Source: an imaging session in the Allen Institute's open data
# Glutamate reaches a visual dendrite just before the mouse twitches

The mouse in this session never settled into a run. It sat in front of a movie for ten minutes and fidgeted, often rocking its wheel by only a few degrees. Dendrites in its primary visual cortex registered even these small movements. Five of 13 glutamate release sites became more active, as much for a twitch as for the start of a long bout, and glutamate began to rise before the wheel turned.

The movie made a different kind of mark. It did not measurably raise the total supply of glutamate, but it influenced the timing of release at about half of the sites. Sites a few micrometres apart could report quite different things. One ten-micrometre stretch of dendrite held an input that marked the start of movement and three that followed the movie. One of those three also flashed just before movements, and another flared up during and after vigorous exertion.

## The system and the experiment

A neuron in the upper layers of visual cortex receives thousands of excitatory synapses. They come from neighbouring cells, from layer 4, from the thalamus and from distant cortical areas. The neuron's spikes blend these messages, whereas the glutamate arriving at each synapse shows them before they are mixed.

The dendrites here carried the fluorescent glutamate sensor iGluSnFR4f. In other work, this sensor brightens within 2 ms of release and fades with a time constant of about 26 ms (Aggarwal and colleagues, Nature Methods, 2025). A fast two-photon microscope followed seven stretches of dendrite in two planes, 150 and 154 µm deep, in upper layer 2/3. The experimenter assigned them to a single neuron, though other labelled processes crossed the field. A red voltage sensor was also being tested but gave no usable signal, so this account covers the neuron's input and not its output.

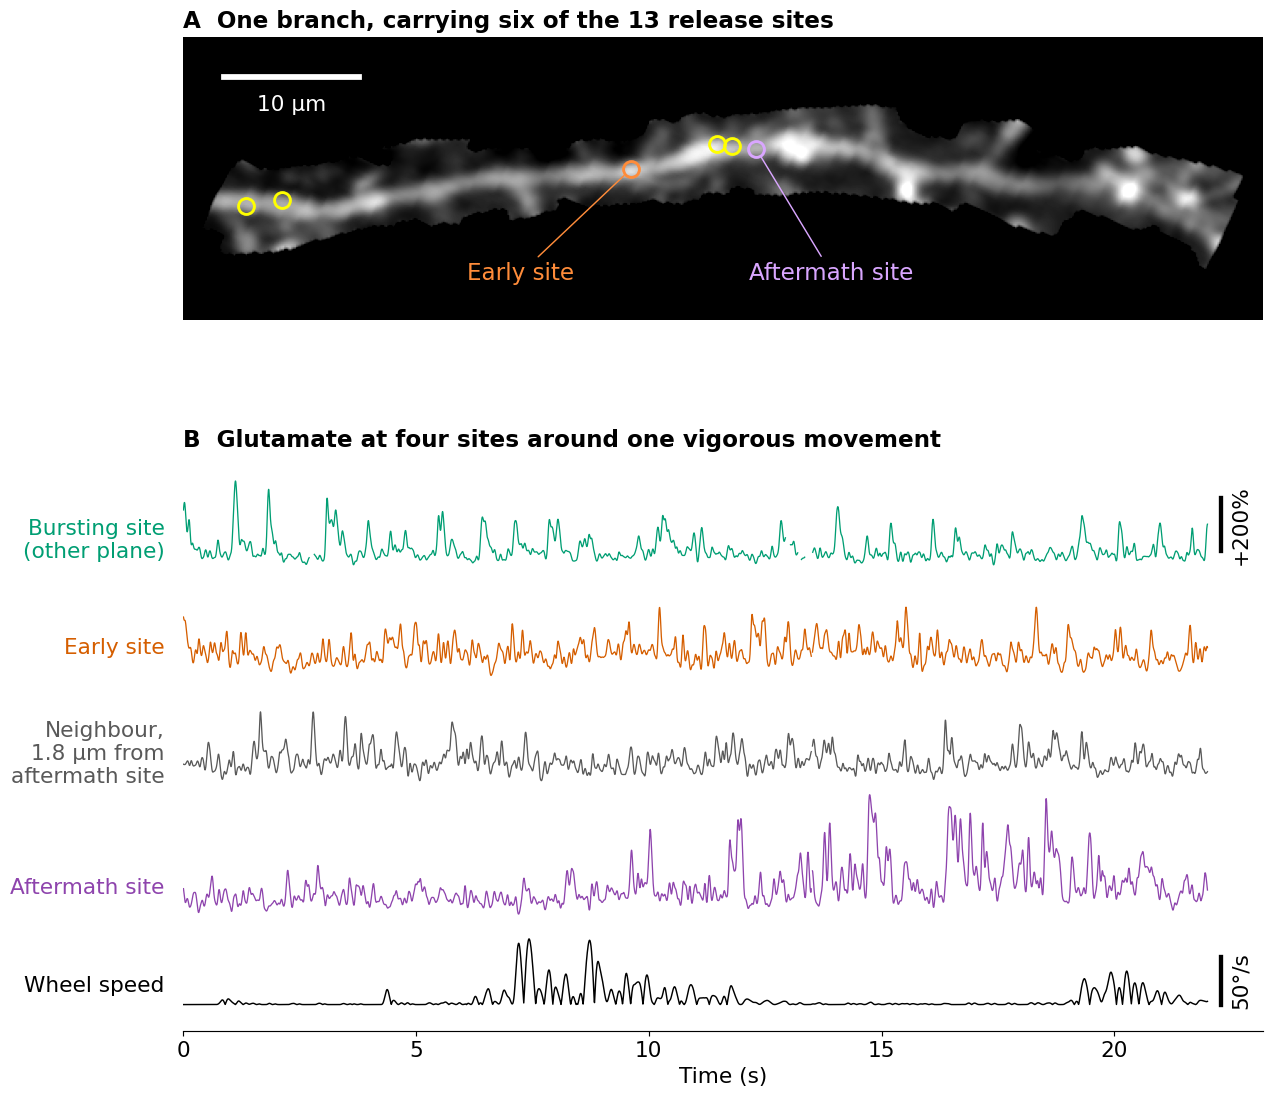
Thirteen release sites stood out from the noise, six of them on the branch in panel A. They are a small sample, probably of the strongest inputs, and a site may contain more than one synapse. Five have nicknames below: the herald, early, late, aftermath and bursting sites. Panel B shows how differently sites behave over the same 22 seconds; the neighbour shown there is the herald site. Percentage changes in glutamate signal refer to a site's usual fluorescence, and "pooled" glutamate means the combined signal from the labelled dendrites in a plane.

Most sites lay on or beside thin, rather smooth shafts. Inhibitory neurons in this area take many of their excitatory synapses on the shaft (Hwang and colleagues, Cerebral Cortex, 2020), so this could be an interneuron. That is only a guess, because the label's cell specificity was not recorded and small spines could have been missed.

The mouse was a four-month-old wild-type male, awake and head-fixed, with no task. It saw 30 s of grey screen and then two showings of the same five-minute "zebra noise" movie of shifting black and white stripes. Imaging ended about 7 s into a final grey period. Bouts of movement filled 23% of the time, yet the wheel advanced less than one full turn. Jolts of the brain matched jolts of the wheel to within about 25 ms throughout, so the two records share a reliable clock.

## A twitch recruits five of the thirteen inputs

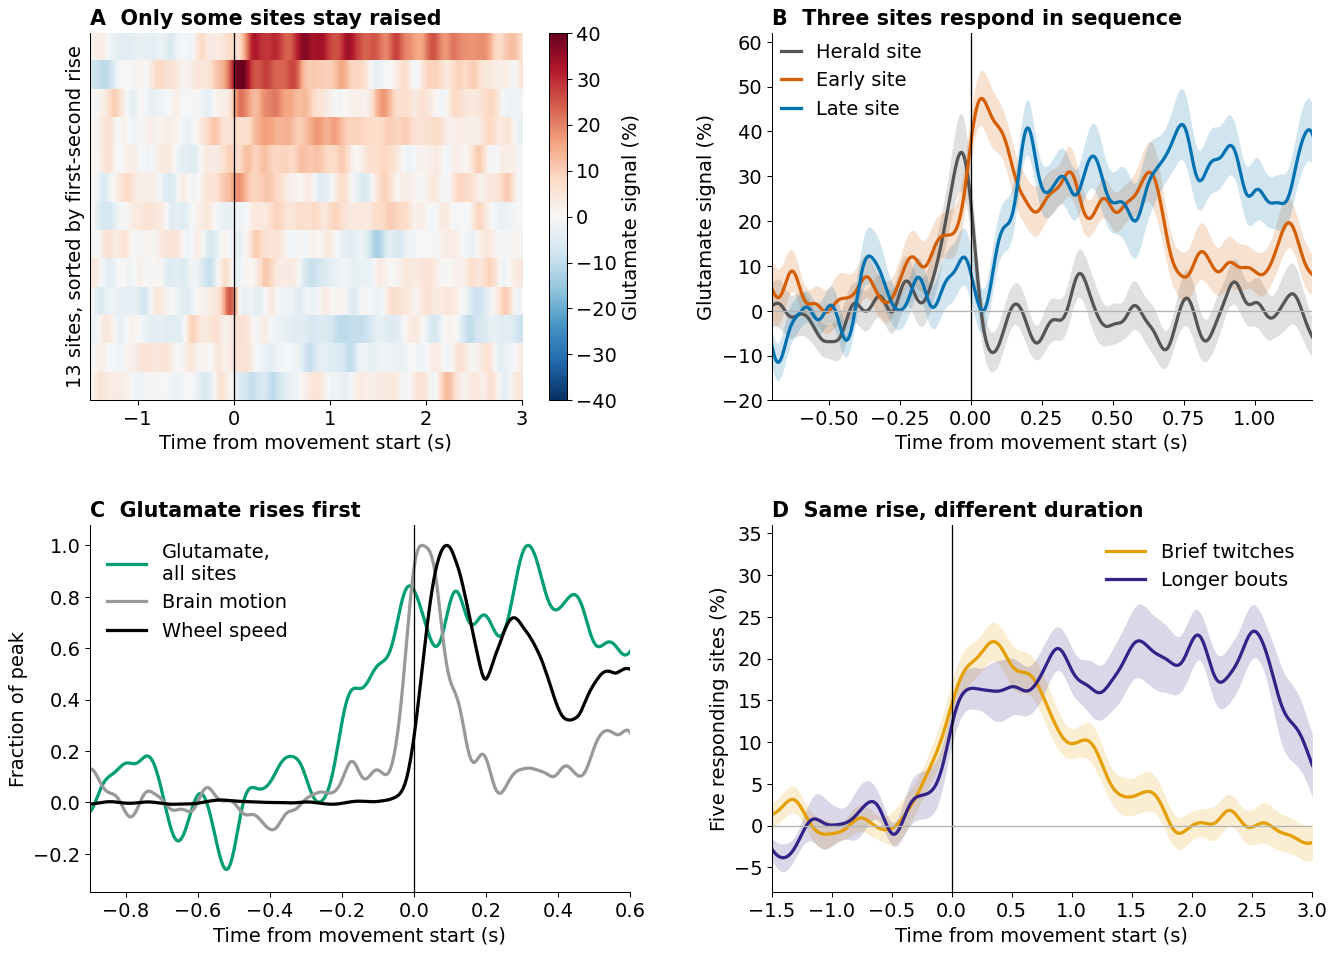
The mouse began to move 45 times after at least three seconds of stillness. In the following second, five sites raised their glutamate signal by 10 to 24%, each well beyond chance (panel A). The other eight changed by between −5% and +6%. The average across all 13 was +6.8%, and it was positive for 43 of the 45 movements. The same sites responded in both halves of the session, with their response sizes correlated at 0.86.

The size of the movement hardly mattered. The 29 brief twitches typically lasted 0.4 s and moved the wheel under 4°, and they raised the average signal by 7.0%. The 16 longer bouts typically lasted 6 s and raised it by 6.3%. The two differed in how long the input lasted (panel D). It had faded about two seconds after a twitch began, but it stayed up during a longer bout. The response also showed no memory of the previous movement: its size was unrelated to the preceding pause, which ranged from 3 to 35 s.

Movement displaces the brain, which can mimic a signal. However, about 85% of the response remained after allowing for the measured displacement. The movie was not responsible either. At the same movie moments in the other showing, the five sites rose by only 2%, against 16% when the mouse moved. They also rose on the few movements made in front of the grey screen.

These sites probably overstate what the whole dendrite receives. Pooled glutamate, which is diluted by sensor lying away from active synapses, peaked at only about 3% and averaged 0.9% over the first second. Movement seems to favour particular inputs more than it lifts them all.

Other work found that fidgets change the activity of 47% of excitatory neurons across mouse visual areas, in brief, sustained or suppressed patterns (Ramadan and colleagues, eNeuro, 2022). Brief and sustained inputs both appear here, but no site was clearly suppressed, although that was the commonest response in their study. The indifference to movement size suggests a signal for entering an active state, at least over the low speeds this mouse reached. Cholinergic axons in visual cortex carry such an on–off signal during locomotion (eLife, 2024; PMC11281783) and might help to switch the presynaptic cells.

## The movement signal starts early and arrives in sequence

Between 250 and 50 ms before the wheel turned, the average site was already 3.8% above baseline, and pooled glutamate was up 1.6% (both p ≈ 0.001). Neither wheel speed nor brain motion had measurably increased by then (panel C above). Feedback from the turning wheel therefore cannot explain the start of the response.

Three sites kept distinct schedules (panel B). The first to peak, the herald site, was not one of the five responders. It averaged 24% above baseline in the last 150 ms before the wheel turned, peaked about 40 ms before, and dropped back as the movement began. Its neighbours, less than 2 µm away on either side, showed no clear rise.

The two strongest responders followed. The early site crept up by about 12% beforehand and then surged, passing half of its peak about 30 ms before the wheel moved and peaking near +50% about 40 ms after. The late site, on another branch, reached half of its peak about 130 ms after the wheel moved and then held near +30%. The order of the three was the same in both halves of the session.

The early and late sites also differed in persistence. Between 1.5 and 3 s into the longer bouts, the early site was only 12% above baseline, while the late site stood at 38%. Together these inputs could tell the neuron that a movement is imminent, that it is starting and that it is continuing.

The earliest inputs might carry a copy of a motor command, or the surge of arousal that precedes an action. Frontal cortex, higher visual areas and higher-order thalamus all supply the superficial layers of this area (Nature Communications, 2024; PMC11130321). A local neuron relaying their message would look the same, however. The face and eyes could not be examined, and they may have moved before the wheel did.

## The movie shapes timing without clearly adding glutamate

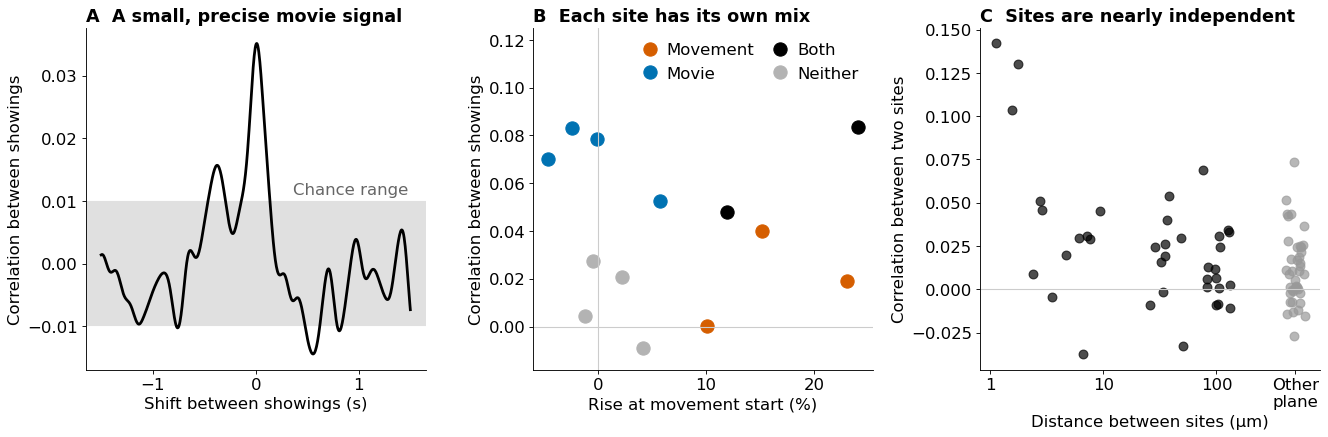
An input driven by the movie should repeat itself when the movie repeats. Six of the 13 sites did so, with correlations between showings of 0.05 to 0.08 in 100 ms steps (each p < 0.01). The average over all sites was 0.04. This is small but about seven standard deviations above chance. The match was best when the showings were exactly aligned, and the peak was only about 130 ms wide (panel A). It held when the mouse was still during both showings, and stray light from the screen did not account for it.

The amount of glutamate barely changed when the movie came on. Pooled glutamate was 0.5% higher in the first 20 s of the movie than in the preceding 20 s of grey, and the 13 sites were 2.8% higher. Both changes lie within ordinary fluctuations, although a single onset could hide an effect of a few percent. The inputs did not tire either. Their fluctuations in the second showing were 96 to 105% as large as in the first, and overall fluorescence drifted up by 6%, for unknown reasons.

Movement is the more conspicuous event, but it does not dominate these inputs. In quarter-second steps, the movie accounted for about 5% of a site's variance on average, and wheel movement, by a more conservative measure, for 2 to 3%. Photon noise contributed roughly a third. More than half was left unexplained.

The summed signal of the 13 sites still repeated between showings (correlation 0.07), but pooled glutamate did not do so detectably (0.01). The likely reason is that different presynaptic cells prefer different moments of the movie, so across many synapses their contributions are swamped by the activity they share. Unreliable vesicle release would further weaken each site's repeatability. So would eye movements, or a movie poorly suited to these cells. The weak signal here should not be taken as a general figure for visual cortex.

## Close neighbours carry different messages

Judged by the first second of movement, three sites followed movement alone, four followed the movie alone, two followed both and four followed neither (panel B above). Even this understates the mixing, because two of the four movie sites, including the herald site, rose just before the wheel turned. A site's movement response said little about its movie response (rank correlation −0.11). There was thus no sign of two exclusive classes of input, though 13 sites make a weak test.

From moment to moment the sites were nearly independent (panel C). Pairs more than 2 µm apart had an average correlation of 0.014, and it made little difference whether they lay within 10 µm or in different planes. The three pairs closer than 2 µm reached 0.10 to 0.14, which blurred light or spreading glutamate could explain.

One arrangement does hint at local order. Three of the six movie-following sites lay within 3 µm of one another, with the herald site in the middle. None showed a net rise in the first second of movement, although the early site, about 7 µm away, rose by 23%. Even these three followed largely different parts of the movie. Each matched its own other showing at 0.07 to 0.08 but matched its neighbours' at only 0.01 to 0.03.

Over whole seconds, shared function mattered more than distance. The five movement sites, spread across three branches, correlated at 0.19, against 0.03 for other well-separated pairs. They still correlated at 0.09 while the wheel was at rest. The simplest reading is that neighbouring synapses belong to different axons, and that some widely scattered axons follow a common state, probably arousal, which varies even without wheel movement.

## A shared flicker continues with or without the movie

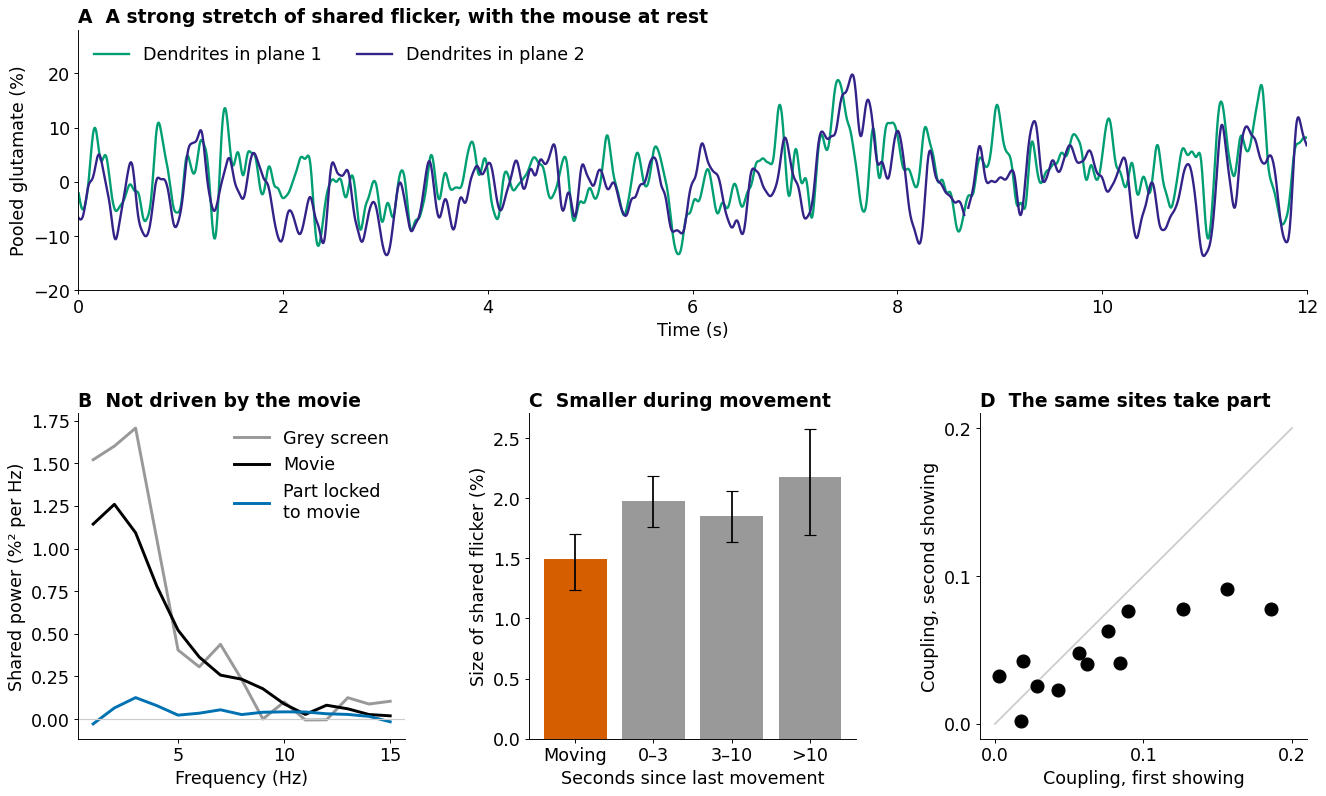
Weak correlations add up when many inputs are summed. Pooled glutamate in the two planes rose and fell together in an irregular flicker at 1 to 5 Hz, riding on slower swings (panel A). In this band the planes correlated at 0.30, and the shared part had a standard deviation of about 1.9% of the fluorescence. The correlation was 0.28 after removing brain motion, and still 0.22 after removing all that the 13 resolved sites could predict. It therefore seems to involve many inputs too faint to see singly.

The flicker was generated almost entirely without reference to the movie (panel B). Only 5% of its power repeated between showings, which is indistinguishable from none. It measured 2.1% during the short grey periods and 1.9% during the movie.

Movement reduced it from 2.0% to 1.5%, a loss of over 40% of its power (p = 0.007; panel C). This goes against a motion artefact, because the brain shook roughly twice as much during movement. The flicker recovered within three seconds. Its most striking episode, at 3.4%, came late in the first showing, when the mouse had been almost motionless for over a minute.

Sites took part unequally, with correlations to the other plane's pooled signal ranging from zero to 0.13. This coupling was a stable trait. Its pattern across sites correlated at 0.84 between showings (panel D) and at 0.60 between grey screen and movie. Strongly coupled sites tended to follow the movie less well, but that trend was uncertain (p = 0.07).

In mouse whisker cortex, 1 to 5 Hz fluctuations are prominent during quiet wakefulness and subside during active behaviour (Pala and Petersen, eLife, 2018). The flicker is probably the synaptic side of a similar state, in which local neurons fire and pause together. If so, movement does two things to this dendrite: it strengthens a few inputs and loosens the synchrony of the rest.

## One input flares during and after vigorous movement

The aftermath site showed no rise in the first second of an ordinary movement (−0.1%). Around the most vigorous bouts, however, it sometimes produced volleys of large flashes, each more than tripling its fluorescence, and these could long outlast the movement. The first figure shows the clearest case. Over five seconds with the wheel at rest, its signal averaged 76% above usual, while its neighbour 1.8 µm away stayed at −1%. A shift in focus or blood flow would hardly be so selective.

It gave about 14 large flashes per minute during the seven most vigorous bouts, and kept the same rate over the 15 s after them. At other times it gave 1.7 per minute. The evidence is thin, because this means 16 flashes during the bouts, 23 after them and 13 elsewhere, and ten of the 23 came from one episode. One vigorous bout produced none, and the pattern was noticed only after the fact.

A plausible guess is that the presynaptic cell fires strongly only at high arousal, which outlasts the movement that accompanies it. Whatever the cause, an input can look indifferent to behaviour on average and still respond strongly in a rare state.

## The clearest input keeps its own schedule

The bursting site had the cleanest signal of the session, and it followed neither movement nor the movie's fast changes reliably. It produced large flashes that typically reached 2.5 times its usual fluorescence. They lasted about 110 ms, longer than expected for a single release event. Their rate was nearly constant: 0.88 per second on the grey screen, 0.85 during the movie and 0.81 around movements.

At most sites, high activity made further activity slightly more likely 250 to 450 ms later. This was the only site where it became less likely, a small effect seen in 17 of 20 stretches of the session. The site also led the shared flicker by about 20 ms, whereas another well-coupled site in the same plane had no lead.

These flashes probably reflect short bursts of presynaptic spikes, separated by pauses while the cell or its vesicle supply recovers. The slight lead suggests a cell recruited early in each wave of local activity, though it does not show that the cell starts the wave.

## What this dendrite receives

In this one mouse, over ten minutes, the dendrites received three kinds of organised input. A faint visual signal differed from site to site. A movement signal reached different sites in turn, beginning before the wheel moved. A shared flicker ran with or without the movie and weakened during movement.

These signals should fare differently when the neuron adds them up. Summing many inputs favours whatever they have in common, which here seemed to be mainly the animal's internal state. The visual message was detectable at the resolved sites but lost in the pooled signal. To extract it, the neuron might weight some synapses heavily or respond to particular coincidences among them. Whether it does so would take a recording of its voltage.

